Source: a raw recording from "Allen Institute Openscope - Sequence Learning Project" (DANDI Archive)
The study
Head-fixed mice on a running wheel passively watch three 2 s greyscale natural movie clips (A, B, C) while two-photon imaging covers four visual cortical areas at two depths each. It asks whether cortical neurons come to predict a learned sequence, and whether this is common to several areas. Random-order sessions come before and after training in the fixed order A-B-C.

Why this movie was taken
One of many recordings, not chosen for its content. Training session, repeats 261-271 of 500, 26 min in; two earlier training sessions on record. Awake female mouse 703102, 141 days, Cux2-CreERT2;Camk2a-tTA;Ai93(TITL-GCaMP6f); primary visual cortex, 159 µm deep. GCaMP6f in upper-layer excitatory neurons brightens when a cell fires. Left: fluorescence, fixed contrast. Right: same field as dF/F against each pixel's median in this clip, 0% black to +69% white, smoothed more; only increases show, and flickering speckle is noise. Clip 0-59.32 s, 142 frames, about 0.42 s apart, each averaging 4 raw frames; single plane, motion-corrected, cropped, shrunk. Raw pixel 1.18 µm. Clips run back to back: C at 0.8 s, A 2.8, B 4.8, repeating every 6 s; no grey screen. Recorded running speed is about 0 throughout.

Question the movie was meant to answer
Which cells, if any, change in fluorescence during the clip, when, and is there any relation to the A-B-C sequence?

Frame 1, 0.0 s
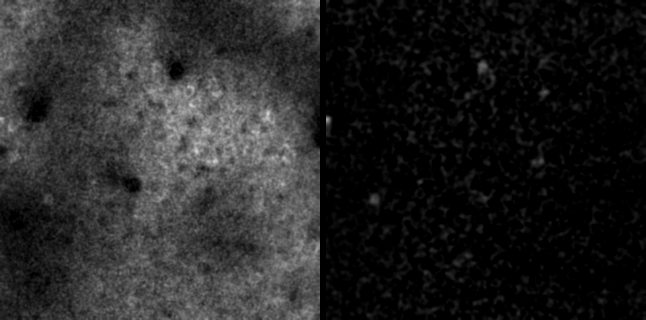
This is layer 2/3 of primary visual cortex in an awake, stationary mouse. The excitatory neurons here receive thalamic-driven input relayed largely through layer 4, along with local recurrent and feedback input, and send their output to higher visual areas. When a neuron spikes, calcium enters through voltage-gated channels and binds GCaMP6f, which brightens within about a tenth of a second and fades over several tenths or longer. Some somata appear as rings, because the indicator fills the cytoplasm but is largely kept out of the nucleus. The haze between them is neuropil, made of dendrites and axons, and the round black gaps are probably blood vessels, which carry no indicator. Broad dim areas probably lie under surface vessels.

The experiment asks whether repeated A-B-C order leads cells to anticipate the next clip, beyond simply responding to image features.

By the timing given, clip B has been playing for about 1.2 s. Activity is sparse, as is typical of layer 2/3: one soma-sized patch beside the upper vessel and another to the left of the lower vessel stand modestly above their medians, each matching a faint cell-like profile in the fluorescence. A third, at the left edge, could be a cell or a border motion effect. One frame cannot link any of them to B.

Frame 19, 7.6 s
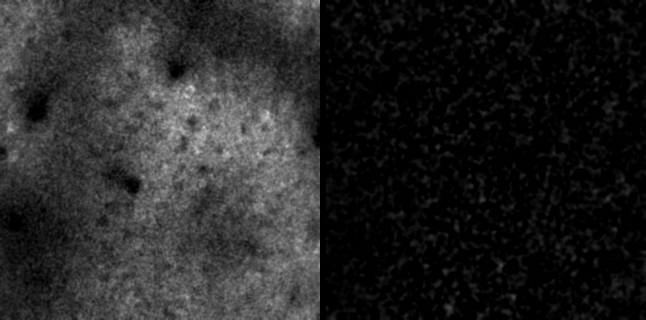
A few layer 2/3 neurons fire briefly while most of the population stays quiet. From 2.1 s, about 1.3 s into clip C, a soma just left of the upper vessel brightens past the top of the dF/F scale, probably a short burst of several spikes. It lies about 25 µm from the patch seen at 0.0 s, so it is probably a neighbouring cell. At 2.5 s another neuron near the lower right responds more weakly.

At 3.4 s, 0.6 s into A, a different group lights together: a ring-shaped soma just below the upper vessel, about 40% above its median, and weaker cells right of centre. One view later it has faded, and a ring-shaped soma at the lower right is active instead. It too has gone by 5.0 s. Such brief events fit rapid calcium clearance and GCaMP6f's fast kinetics.

About 0.7-1.1 s into the next B, a cell right of centre rises by about a quarter, and the 0.0 s cell left of the lower vessel rises only just above noise. A B response is therefore neither shown nor excluded. The field is quiet at 7.6 s, but C is only 0.8 s old, so whether the late-C pair will repeat remains untested.

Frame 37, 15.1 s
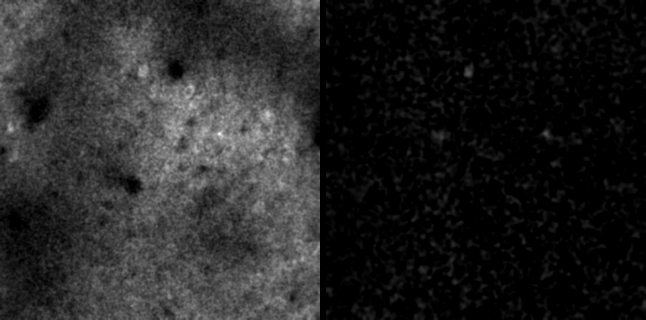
One layer 2/3 neuron is clearly tied to the cycle. The soma just left of the upper vessel, which fired late in C at 2.1-2.5 s, is off scale again at 8.4 s and at 14.3 s. In all three cycles it is silent until about 1 s into C and active by 1.2-1.5 s, then fades across the switch to A. Its response does not weaken: the dimmer views at 8.8 and 15.1 s catch a decaying transient.

The simplest explanation is drive from features late in C. Anticipation of A is possible, but the fixed order cannot separate the two; random-order sessions could.

Its lower-right partner from 2.5 s does not visibly return. Other responses do repeat. A small elongated profile near the right edge brightens at the C-to-A switch, at 8.8 s and more weakly at 14.7 s, as it did at 2.9 s. Right of centre, one cell seen in A at 3.4 s rises again 0.3-0.5 s into A, at 9.3 and 15.1 s, and a second accompanies it at 9.3 s. In B, the cell left of the lower vessel clears noise at 11.4-11.8 s, and a weaker one right of centre rises with it as at 5.5 s. Diffuse patches at the switches may be out-of-focus cells or neuropil.

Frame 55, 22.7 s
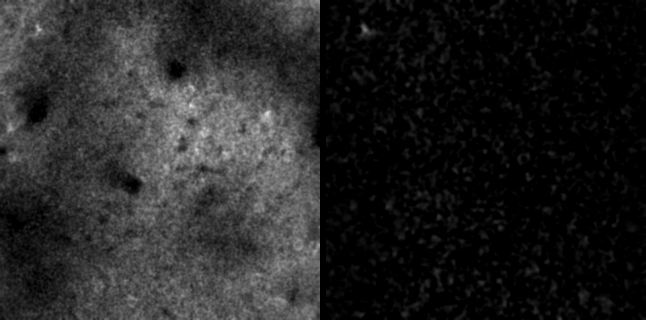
The cell just left of the upper vessel fires again in a fourth consecutive cycle. It passes the top of the dF/F scale at 20.2 s, about 1.4 s into C, having been silent at 1.0 s, and is back near baseline at 21.5 s. Onset this far before A favours drive by C's images, though anticipation is not excluded.

Other neurons mark different phases. The cell at the lower left, weaker in the previous B, responds strongly 0.9 s into this one, while the weaker early-B cell right of centre rises with it. Left of the lower vessel, another fires with the main C cell, as it did faintly in the first two cycles. A faint lower-right response also accompanies them, so the 2.5 s pairing may not have been incidental. The elongated profile near the right edge brightens once more at the C-to-A switch.

A's responses are less regular. At 15.6 s, 0.8 s into A, the second right-of-centre cell from 9.3 s fires again, so this pair has now followed three A clips. At 21.5 s, 0.7 s into the next A, that pair stays quiet, and instead ring-shaped somata brighten below the upper vessel and, two of them, at the lower right; one is the 3.8 s cell. By 22.7 s only a small upper-left patch remains.

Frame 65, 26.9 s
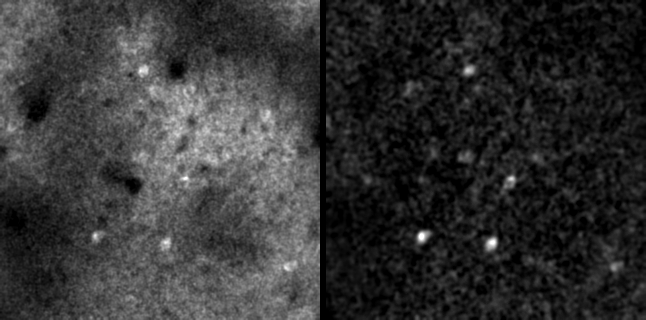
The layer 2/3 population hands activity from one small set of neurons to another as the clips change. About 0.8 s into B, the lower-left cell fires, marking this phase in a third consecutive B. A lower-right-edge neuron, one of the two seen in A at 21.5 s, responds near the top of the dF/F scale until at least 24.0 s. Both are nearly silent as C begins at 24.8 s, so their calcium clears within about 0.8 s. Two other lower cells flare 0.4 s into C and are gone one view later.

The cell left of the upper vessel then fires in a fifth consecutive cycle: absent 0.9 s into C, clear at 1.3 s, and fading 0.1 s into A. This onset fits drive by a particular C image, though learned timing remains possible. A lower-right soma, its partner from 2.5 s, brightens and fades alongside it, strengthening the case for shared C-related input.

Two lower cells and a smaller central one are bright at 26.9 s, at the switch to A. The lower pair was already active at 26.5 s, 1.7 s into C, so A's images cannot have started it. The faint field-wide rise, about 3%, may be neuropil activity or slight focus drift.

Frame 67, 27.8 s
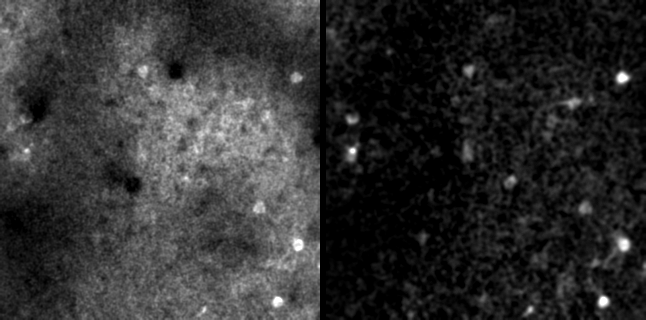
Different neurons fire in quick succession during early A, and ordinary calcium decay can account for how fast they fade. The two lower cells bright at 26.9 s fall to less than a third of their peak in one view, a step similar to that seen after brief responses earlier in the clip. GCaMP6f's half-decay after a five-spike train is about 0.3 s in hippocampal dendrites (PMC5138832), so a 0.4 s gap can empty a weak response. The field does not visibly shift sideways, although a small axial movement cannot be excluded.

Right of centre, the early-A cell of the first three cycles returns at 27.3 s, 0.5 s into A, after missing the last one. The small central cell dips and returns, which probably means two separate responses, while the cell left of the upper vessel fades slowly.

A lower-right-edge ring-shaped soma rises over two views, to 1.0 s into A. It is the neuron that was near the top of the scale in B at 23.6-24.0 s, so it does not mark A alone. A neuron below it brightens in step. Cells near the upper right and left edge appear at 27.8 s, making the field unusually active. Thin processes, one beside the ring-shaped soma, are probably dendrites filling with calcium.

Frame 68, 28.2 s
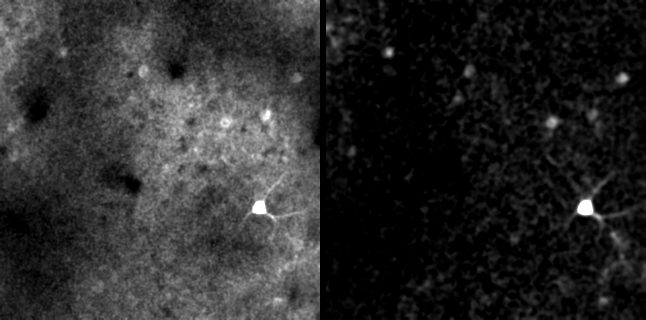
A neuron at the lower right has probably fired a high-frequency burst 1.4 s into A. Its soma rose modestly from 27.3 s, to about 30% above baseline at 27.8 s, and now exceeds the top of the dF/F scale, while several processes light up around the cell body. These are probably dendrites: in mouse layer 2/3 pyramidal cells, back-propagating spikes open voltage-gated calcium channels in many, though not all, branches (PMC8979587). A shift in plane may expose more of the arbor, but it is unlikely to explain so large a rise by itself. One burst cannot be tied to A; it could be spontaneous, so the next A is the test.

The lower-right-edge ring-shaped soma has dropped to under a third of its signal 0.4 s earlier, and the left-edge pair and lowest cell have faded sharply, all within reach of GCaMP6f decay after a few spikes. A ring-shaped cell right of centre appears, while its right-hand neighbour rises by about a quarter. The active set is therefore still turning over late in A, through brief responses of different cells.

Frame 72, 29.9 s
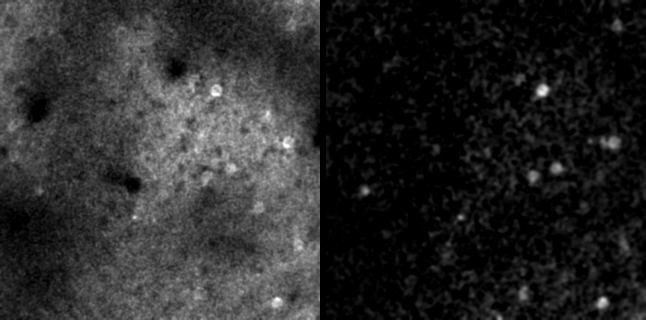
The bursting lower-right neuron clears its calcium while a new set of layer 2/3 cells takes over early in B. Its dendrites go dark by 28.6 s with the soma still off scale. Thin dendrites have more membrane per volume, so pumps probably empty them sooner, though their weaker signal also reaches the noise earlier. The soma then falls steadily over 1.2 s to near baseline, which supports a real burst over movement.

The field is otherwise quiet 0.2 s into B. By 0.6 s several neurons respond, including a pair beside the upper vessel and the lower-right-edge cell, which drops to about a third 0.4 s later. That cell was also strong in the previous B, but it fired in A at 27.8 s as well, so it is not specific to B. The right-hand cell of the upper pair strengthens as its partner fades, while another cell near the right edge holds and two central cells rise. This staggering suggests tuning to different B images. The lowest cell, seen in A, is bright again, so it is not A-specific either.

The lower-left B cell is absent 1.1 s into this clip, a phase at which it was active in the three previous B clips. Fine structure across part of the field changes slightly at 29.9 s, so a small axial shift is possible, but a failed response is too.

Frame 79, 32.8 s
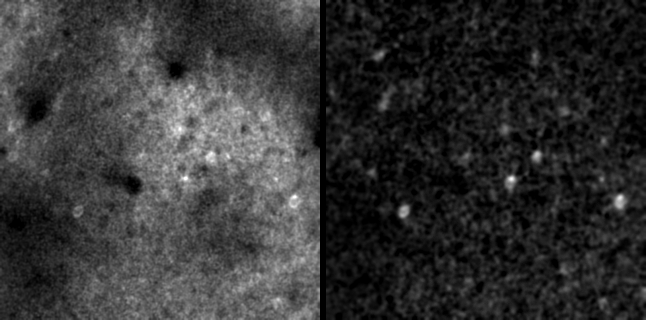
Small sets of layer 2/3 neurons keep taking turns, but the best sequence-linked cells miss this cycle. Late in B, 1.5 s in, a cell at the left, one just above the lower vessel and a right-edge pair flare together. The left cell and the lower of the pair stay bright 0.4 s later, while the others largely clear.

By 0.3 s into C, another lower-right soma is off scale, with a thin process, probably a dendrite, running from it. The lowest cell, already active in A and B, fires strongly again, so it follows no single clip. The lower-left B cell, silent through B, now fires 0.3-0.8 s into C, so its link to B is not exclusive.

The cell left of the upper vessel shows no rise from 1.2 s into C to the switch. The tissue around it looks unchanged at those moments, which favours a failed response over loss of the plane. Its response is therefore probabilistic, as natural-movie responses in mouse V1 often are (PMC8397750). The wheel record turns slightly backward, about -1 cm/s, from 30 s, so a change of posture or arousal is possible.

At the switch to A, several somata appear over a diffuse rise like that at 26.9 s, the small central cell among them again. This is too early for A's images to drive much; late-C input, anticipation or focus drift remain possible.

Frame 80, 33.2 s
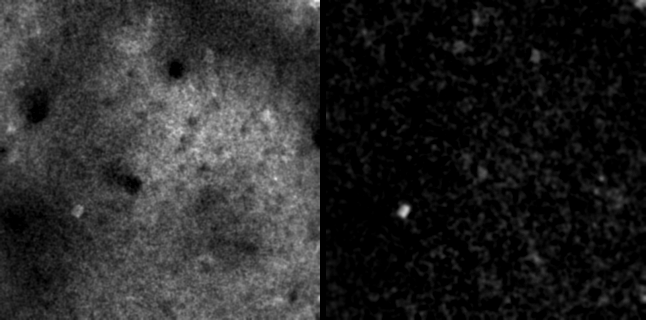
The burst of somata at the C-to-A switch was brief, and most of those neurons are already back near baseline 0.4 s into A. Two central neurons have almost no signal left and one near the right edge has fallen to about a third, together with the diffuse rise. The bursting neuron at 28.2 s took about 1.2 s to clear, but its response was far larger; GCaMP6f after a few spikes can fade this much in one view. Brief firing is thus enough to explain the change, though a small focus shift could add the diffuse part.

The neuron below and left of the lower vessel is informative because it stays bright: its signal is slightly higher than at the switch, so it probably keeps spiking while the others stop. Its ring now looks more filled, but its position and outline are unchanged, so this could be a plane shift of a few micrometres or simply brighter cytoplasm and noise. One persisting response cannot be tied to A. Whether the brief group reflects late-C drive, anticipation or chance activity needs further cycles.

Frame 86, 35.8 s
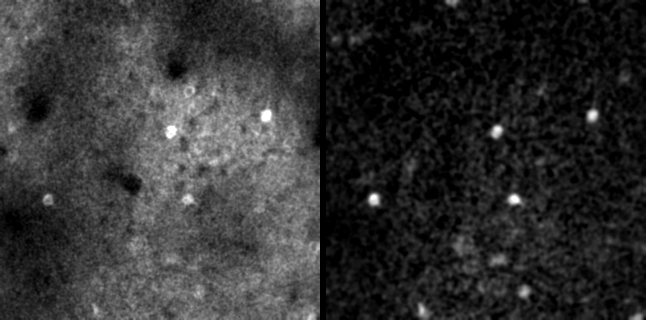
A neuron at the lower right, apparently the one that burst 1.4 s into the previous A, has passed the test set then. At 34.1 s, 1.3 s into A, its soma jumps off scale and its dendrites light up again. The dendrites are dark 0.4 s later and the soma is down to about 25% above baseline by 34.9 s, the same order of calcium clearance as before. Drive by a particular A image now looks likelier than a spontaneous burst, though two cycles are few and a fixed order cannot exclude learned timing.

A second neuron near the right edge fires strongly by 34.5 s, still 0.3 s before B, with a short process filling. It stays off scale at 34.9 s and fades over about a second, as expected of a larger or repeated burst.

In B, the lower-left cell returns to its usual phase after missing the last B, rising from 35.3 to 35.8 s, and a cell below the upper vessel rises with it; another, lower and central, joins 1.0 s in. The cell that persisted from 33.2 s did not fade gradually: it held near 50% until 34.1 s, then fell to near baseline within 0.4 s, as if sustained firing had stopped.

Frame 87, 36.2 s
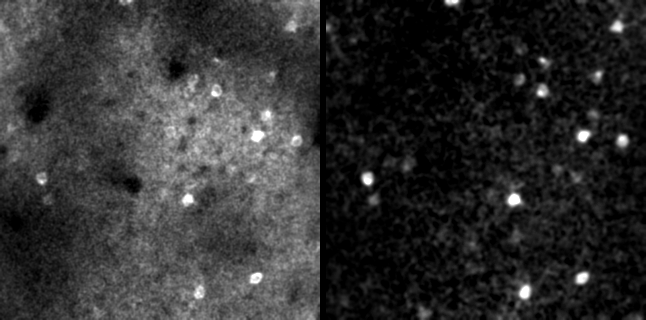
A large group of layer 2/3 neurons fires together as B reaches 1.4 s, replacing part of the previous set. The cell below the upper vessel drops from about 50% to 15%, and the lower-left B cell, still visible as a ring, falls to under half. Both declines are ordinary for GCaMP6f over 0.4 s. A ring-shaped soma near the upper vessel dims but stays near its own median.

The lower central cell brightens further and a lower cell doubles, so they are probably still accumulating calcium from continued spiking.

New somata include one just above the fading lower-left cell, two toward the right edge, one at the lower right and several near the upper right. The lower-right one was off scale early in C at 31.1 s, so it is not a B cell. The left one is the cell that flared 1.5 s into the previous B, which favours drive by a late-B image for that cell. The right-side pair is not the previous B's right-edge pair: it lies well above it. Most of this group is therefore new to this phase, and the next B is the test. A surge of arousal, which the slightly backward wheel movement since 30 s might accompany, could also raise many cells at once.

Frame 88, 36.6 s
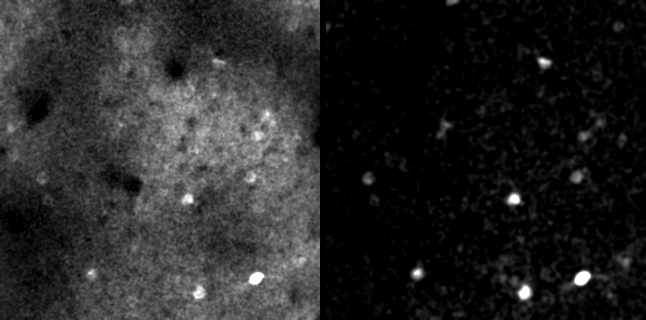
A lower-right neuron keeps firing late in B while much of the late-B group falls silent. Its soma, a ring at 36.2 s, is now a saturated disc 1.8 s into B, with thin processes on both sides. Calcium has probably spread into its proximal dendrites during a burst. It is the soma that was off scale early in C at 31.1 s and lies well below the neuron that burst during A, so it answers no single clip.

The left cell falls to about a third and the right-side pair fades too. Only the left cell repeats from the late part of the previous B; the right-side cells there were different ones. Known GCaMP6f kinetics allow such a drop after a few spikes, which supports brief drive by a late-B image for the left cell.

The lower central cell and a low cell near the bottom stay bright, and a small profile up and right of the upper vessel brightens further as its neighbour goes dark, so the loss is selective. A lower-left cell and a right-of-centre ring-shaped soma also rise, too near C to separate B drive from anticipation.

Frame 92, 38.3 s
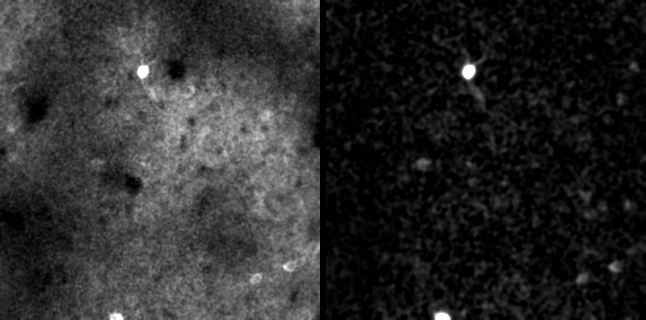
The most reliable C-linked neuron fires again, left of the upper vessel. Silent 1.1 s into C, it passes the top of the dF/F scale by 1.5 s, while processes extend from its soma. They are probably dendrites filling with calcium during a burst. It now appears in six of seven cycles, silent each time until 0.8-1.1 s into C and up by 1.2-1.5 s. So regular an onset supports drive by one C image with variable gain, as reported for natural-movie responses in mouse V1 (PMC8397750). The missed cycle was probably a failed response. Learned timing remains possible.

The population was sparse beforehand. Most late-B cells faded as C began, but the lower-right burster stayed saturated to 37.4 s, then faded to a ring by 38.3 s. Its disc at 36.6 s was therefore probably signal saturation, not a plane shift. A right-of-centre cell, below the one that rose late in B, peaked 0.6 s into C, then faded.

A cell at the bottom edge also flares with the C cell, far more strongly than its weak response late in C at 26.5 s. The lower-right partner from 2.5 and 26.5 s brightens weakly, as does the cell left of the lower vessel that accompanied it at 20.2 s.

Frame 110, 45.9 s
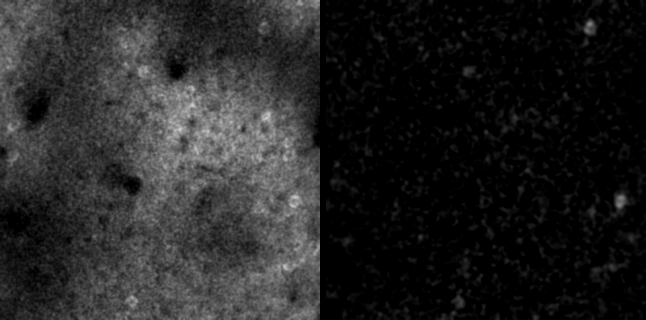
Layer 2/3 now repeats much of its sequence over a full cycle. In A, the lower-right neuron that burst at 28.2 and 34.1 s does so again at 40.4 s, 1.6 s in: its soma is off scale with dendrites lit, and 0.4 s later they are dark while the soma fades. Three consecutive A clips make chance bursting unlikely. Just before it, a separate soma about 13 µm away peaks 0.7 s into A, and two right-hand cells follow at 1.2 s.

In B, after a lower cell flares at the switch, the lower-left cell and the lower central cell rise by 0.9 s. At 1.7 s the low cell near the bottom and the profile up and right of the upper vessel join them, as in the late-B group of 36.2-36.6 s. This recurrence favours real drive by B over movement.

Late in C, the cell left of the upper vessel is off scale 1.4 s in, its seventh response in eight cycles. The bottom-edge soma is again saturated, having begun weakly earlier in C, and the lower-right partner is clearly active. Shared input or similar tuning is the simplest explanation, though a learned temporal signal could also be shared.

In the present A, the soma beside the burster returned at 0.6 s, and the two right-hand cells glow again at 1.1 s, more weakly than in the last A. The burster's phase is still to come.

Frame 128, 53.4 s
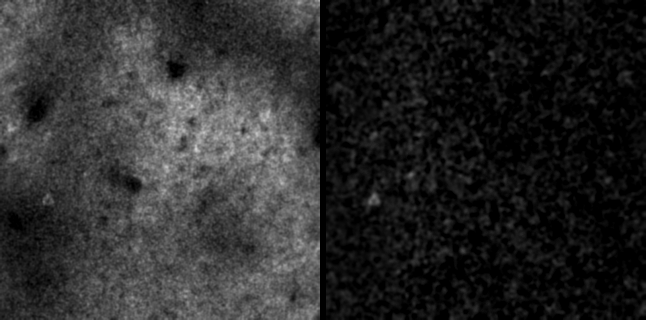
Layer 2/3 keeps partly repeating its sequence, with different neurons marking each clip. The C group fires again: silent 0.8 s into C, the cell left of the upper vessel is clear by 1.3 s, its eighth response in nine cycles, and is fading 0.1 s into A. The bottom-edge cell joins it strongly for a third consecutive cycle. A lower-right neuron is active with a curved process, probably its dendrite, and the elongated right-edge profile brightens at the switch to A, as in most cycles. Most have cleared by 52.2 s.

A's cells return more weakly. The lower-right burster rises only slightly at 46.3 s, 1.5 s into A, without visible dendrites, and is silent at that phase in the next A. Its neighbour fires 0.5 s into that A, and the two right-hand cells glow faintly at 0.9-1.4 s, their third consecutive A. The burster's gain has fallen, so its drive by A is real but unreliable, or its earlier bursts depended on the animal's state.

In B, the lower-left cell is absent at 0.3 s, strong at 0.7-1.2 s and visible again 0.6 s into the next B. The lower central cell and the profile up and right of the upper vessel follow, a third late-B recurrence at lower gain. Rising after B begins favours drive by B's images over anticipation, although fixed order still cannot exclude learned timing.

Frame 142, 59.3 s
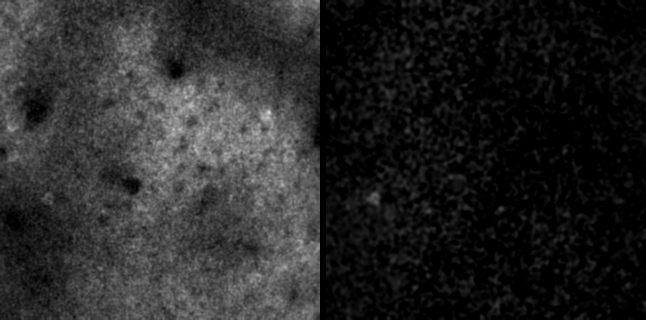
Over its last full cycle, layer 2/3 repeats the same partial sequence. The lower-left B cell and the lower central cell peak 1.1 s into B and are fading at 1.5 s, when small somata right of the upper vessel and across the lower field join them, a fourth appearance of the late-B group. Most are quiet 0.7 s into C, when one ring-shaped soma at the lower right is active, the cell that marked this phase at 37.4 s and, more weakly, at 49.6 s.

The cell left of the upper vessel, silent then, is off scale 1.6 s into C, its ninth response in ten cycles. The bottom-edge cell fires strongly with it for a fourth consecutive cycle, and the weaker C cell up and left of the lower vessel responds. By 0.4 s into A only residue remains, as calcium clears.

A then has its own brief series. The soma beside the earlier burster rises at 0.4 s, and the two right-hand cells fire at 1.3 s, in a fourth consecutive A; nearly everything is silent by 1.7 s. The burster does not respond, so its link to A has lapsed while its neighbours' persists. The B cell then returns 0.5 s into B, having been absent 0.3 s before it. Clip-locked visual drive is the simplest explanation; separating it from learned timing requires the random-order sessions.

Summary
Layer 2/3 excitatory neurons of primary visual cortex combine thalamic-driven input from layer 4 with local and feedback input. Here they fire sparsely: a few burst, GCaMP6f reports the calcium, and clearance takes most signals to about a third within 0.4 s while other cells take over. The cell left of the upper vessel, the clearest example, fires late in C in nine of ten cycles (first at 2.1 s, last at 56.4 s) and fails near 32.4 s. A bottom-edge cell joins it strongly in the last four cycles. The lower-left cell is clear in seven of nine complete B clips, barely visible in the first and absent in the fifth, when it fires early in C instead. A late-B group, first together at 36.2-36.6 s, returns near 42, 48 and 54 s. A lower-right cell bursts in three consecutive A clips (28.2, 34.1, 40.4 s), is weak at 46.3 s, then silent. From about 26.5 to 37 s many more cells are active. Fading is no faster then than elsewhere, so movement is not needed to explain the turnover, although a slight axial shift near 30 s is likely.

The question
Partly answered. Many cells change, mostly briefly, and several follow the cycle. The C cell is the strongest: it is silent until 0.7-1.2 s into C and up by 1.2-1.6 s in all nine responses. The lower-left B cell is almost as regular, rising 0.4-0.8 s into B and never before it in the B clips where it responds. A's cells change: a right-of-centre pair leads in early cycles; in the last four A clips, a soma beside the burster fires at 0.4-0.7 s and two right-hand cells at 0.9-1.4 s. Many other cells fire once or across clips. Onsets after each clip begins make drive by its images simplest, but the fixed order cannot separate that from learned timing or anticipation. Random-order sessions are needed, and ten cycles in one mouse show nothing about learning.

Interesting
1. The B and C cells fail in the same cycle, B from 28.8 s and C from 30.8 s, within the busiest period and about when the wheel turns slightly backward (30-36 s). Tissue around the C cell looks unchanged at its missed phase, so its failure is probably neural, perhaps from a change of arousal or eye position; the B cell's miss coincides with a small change in the field, so the plane may have shifted. Moderate confidence. Pupil, eye and face tracking with volumetric imaging would test this.

2. The A burster's dendrites brighten with its soma at 28.2, 34.1 and 40.4 s but are dark 0.4 s later, before the soma clears. Back-propagating spikes with faster clearance in thin processes could explain this; moderate confidence, because the dendritic rise is only about 10-25% and may fall below detection. Fast imaging with a calcium-insensitive structural marker would test it.

3. A small elongated profile near the right edge brightens at the C-to-A switch in eight of ten cycles, missing those at 26.8 and 32.8 s. It could signal late-C features, the transition or anticipation of A; each view averages 0.4 s, so its onset cannot be placed securely on one side of the switch. Moderate confidence in the timing, low in the cause. Faster imaging with A swapped or omitted would separate these.

